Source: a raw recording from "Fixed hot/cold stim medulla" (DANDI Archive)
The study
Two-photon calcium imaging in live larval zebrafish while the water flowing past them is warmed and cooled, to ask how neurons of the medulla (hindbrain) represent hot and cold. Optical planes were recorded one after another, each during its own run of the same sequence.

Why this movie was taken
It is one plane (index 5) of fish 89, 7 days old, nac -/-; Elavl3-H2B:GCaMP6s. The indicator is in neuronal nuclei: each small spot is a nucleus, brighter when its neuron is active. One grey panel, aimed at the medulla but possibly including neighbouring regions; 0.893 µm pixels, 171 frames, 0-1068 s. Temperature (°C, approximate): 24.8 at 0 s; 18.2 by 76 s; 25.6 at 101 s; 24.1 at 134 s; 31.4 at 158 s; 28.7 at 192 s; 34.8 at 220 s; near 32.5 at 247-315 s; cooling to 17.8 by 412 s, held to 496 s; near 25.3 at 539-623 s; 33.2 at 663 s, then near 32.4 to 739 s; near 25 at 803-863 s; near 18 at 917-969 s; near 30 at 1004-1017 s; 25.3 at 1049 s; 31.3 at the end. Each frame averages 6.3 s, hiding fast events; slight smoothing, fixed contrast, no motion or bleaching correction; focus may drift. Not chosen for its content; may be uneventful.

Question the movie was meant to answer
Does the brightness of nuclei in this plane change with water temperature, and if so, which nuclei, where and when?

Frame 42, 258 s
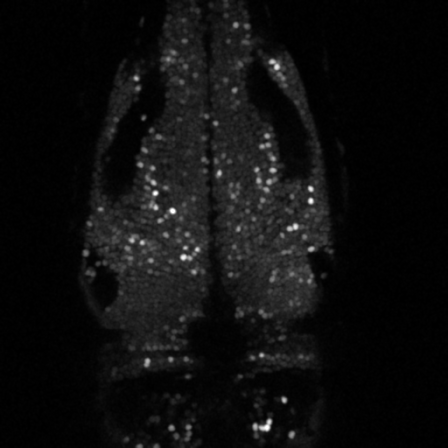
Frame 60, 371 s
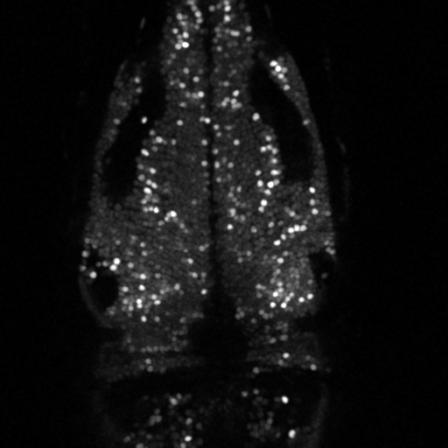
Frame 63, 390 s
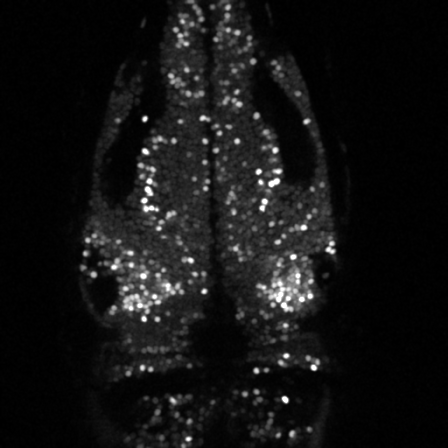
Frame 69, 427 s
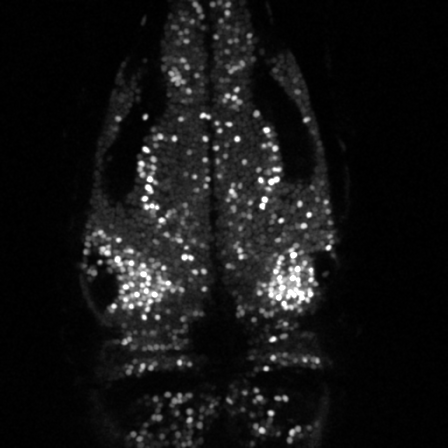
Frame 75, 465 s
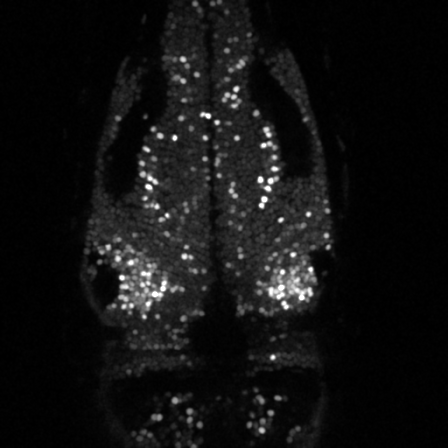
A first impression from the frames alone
A one-sided group of hindbrain neurons may carry a slow trace of recent heat that outlasts the heat itself. The frames show these three groups active together in both warm holds (239-302 s, 729-760 s). They stay bright or strengthen during cooling (333-371 s, 792-798 s), then fade near 390-396 s and between 823 and 854 s. At 371 s the water is near 24 C, yet they are bright. At 25-57 s and 854-880 s, with water near 25 C or cooling but no immediately preceding heat, they are dim. The nearby lateral row has nearly the same nuclear layout at 50, 798, 854 and 880 s, so depth alone explains this poorly and the notes' reading of the caudal strip as possibly pure depth looks too cautious. Inference: slow heat integration, heat-offset drive or a lasting heat-induced state. Cells active at the same temperature only after heat would give the hindbrain thermal history.

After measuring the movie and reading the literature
Hindbrain neurons lag heat and outlast it
In one fish, a few hindbrain neurons stayed silent when the water first became hot, switched on only after about half a minute to a minute or more of heat, and stayed active while the water cooled again; a second fish shows similar cells, less securely.

The first reader saw three groups of nuclei bright in both long warm periods and still bright as the water cooled. All 10 nuclei I measured do this in both episodes, though they were chosen for being bright; a search of the whole plane finds 26 of 450.

Nuclei in the caudal strip also ignore the arrival of heat. They sit at baseline through about 60 s at 29-34.8 °C, switch on at 232-239 s, and peak during cooling. In the second episode they are silent at 33 °C at 660-672 s and switch on at 685-697 s. At 30 °C the strip reads 0.00 and 0.01 on warming but 0.82 and 0.76 on cooling.

The imaged plane moves with the thermal cycle, so I used nuclei that never light up as landmarks. For the strip, silent hot frames match active ones at r about 0.76-0.84, as two dark frames do (0.84), with two exceptions at 220 and 665 s; the silence is real. For chain and edge the match is only partial, and comparisons at 27 °C fail the test and are dropped. Thermal lag is excluded by warm-tracking nuclei in the same frames, which start at 151 s and fall to half by 333 s.

In 10 of 10 nuclei, smoothed temperature predicts the second half of the recording (R2 0.37-0.82) better than present temperature (-0.17 to 0.26) or cooling (0.03 to 0.23). Slow heat boosted by cooling does as well, and two episodes cannot separate these.

The one-sided reading fails: shallower planes of this fish have such cells on both sides, and this plane has left counterparts, mostly weaker. Fish 72 has 5 similar spots out of 20 beside the cold patch, but its depth is not matched, so it is supportive rather than a clean repeat. Fish 91 is unconvincing.

Seen: delayed, history-dependent activity, secure for 5 strip nuclei in one fish, likely for 5 others. Untested: why. Slow integration, a heat-gated response to cooling, or a bodily or behavioural state produced by heat all remain; nothing recorded here separates them. 'Lasting state' overstates it, since the strip is dark within about 30 s of the end of cooling at 25 °C.

Averaging over 6.3 s cannot create such delays, though it hides bursts. No source paper was available. The nearest paper opened, PMC10310322, puts slow heating cells mainly in forebrain and fast rate cells in hindbrain, using 10 s histories; what remains new is the long silent delay and carry-over in hindbrain cells.

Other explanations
1. Depth change. The plane does shift with the thermal cycle. Rejected as the main cause for the strip, whose silence in heat and whose fading both occur in plane. About 3% for the strip, 15% for chain and edge, and open for fish 72 (0.44-0.63 against 0.76 for adjacent frames).

2. Slow warming of tissue or sensor lag. Rejected: warm-tracking nuclei in the same frames rise at 151 s and 634 s and fall to half by 333 s and 747 s. About 3%.

3. Heat-gated response to falling temperature. Switch-on comes at or just after the peaks of 34.8 and 33.2 °C, when water begins to cool. Against a plain cooling response: silent, in plane, at 163-188 s while cooling from 31 to 29 °C, and cooling-only models fail. A gated form fits as well as slow heat. About 30%. It still needs heat history or a higher heat threshold.

4. Arousal, movement or a body state caused by heat. Not testable. About 40% as the source of the slow signal. Strip nuclei join the whole-field burst at 993 s.

5. One-sidedness. Not supported: left nucleus (242,142) follows the same course in this plane, others weakly, and planes 1 and 2 are bilateral. Plane tilt is the likely reason (inference).

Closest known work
PMC10310322 (MINE, eLife 2023; opened at passages), the nearest: larval zebrafish with nuclear calcium imaging during heat stimuli. Same: neurons with slow heating or cooling receptive fields; the authors note that a 10 s history may be too short. Differs: slow heating and cooling clusters enriched in forebrain; cluster 3, almost exclusively hindbrain, computes heating rate over shorter timescales. Left as new: hindbrain cells silent for tens of seconds of heat and active into cooling.

PMC12151342 (PLoS Comput Biol 2025; opened at passages): temperature and swim history over 1-10 s shape swim starts. Differs: far shorter timescale, no such cell group in the passages read.

PMC13583002 (opening only): gut and vascular interoception in larval zebrafish; bears only on the body-state rival.

Haesemeyer et al. 2018 and preoptic/habenula temperature papers are leads from memory, not checked.

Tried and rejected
Everything that went against the reading: 27 °C comparisons not depth-matched, withdrawn. Chain/edge only partly depth-matched. Fish 72 not depth-matched; 15 of 20 bright spots in that box show other patterns. Its smoothed-temperature r2 of 0.88-0.92 is in-sample. Fish 91 template count 5 against 14 for a rolled control; fish 72 14 against 8. Rolled control in the window test reaches 59 in main, 52 in fish 72, because some rolls land on true warm or cold classes, so counts alone prove nothing there. One-episode-only hysteresis is commoner than two-episode: 51 v 37 in main, 84 v 13 in fish 91. The third, brief warming (30 °C at 1005-1017 s) drove none of the cells, but the plane is only partly matched (0.70 strip, 0.49-0.61 chain/edge). Gated integrator generalised less well (0.51-0.67). A check failed on an import and was rerun.

Processing: each frame averages 15 raw frames (6.3 s) in time, with 0.8 px smoothing, resizing and fixed contrast; there is no depth projection. Averaging cannot create 60 s delays. It blurs fast activity, so 'sustained' could be repeated bursts. I undid the stated gamma; saturated pixels are about 0.05%, which may flatten the brightest peaks. The movie omits only the last 11 raw frames, so excerpting is not a cause.

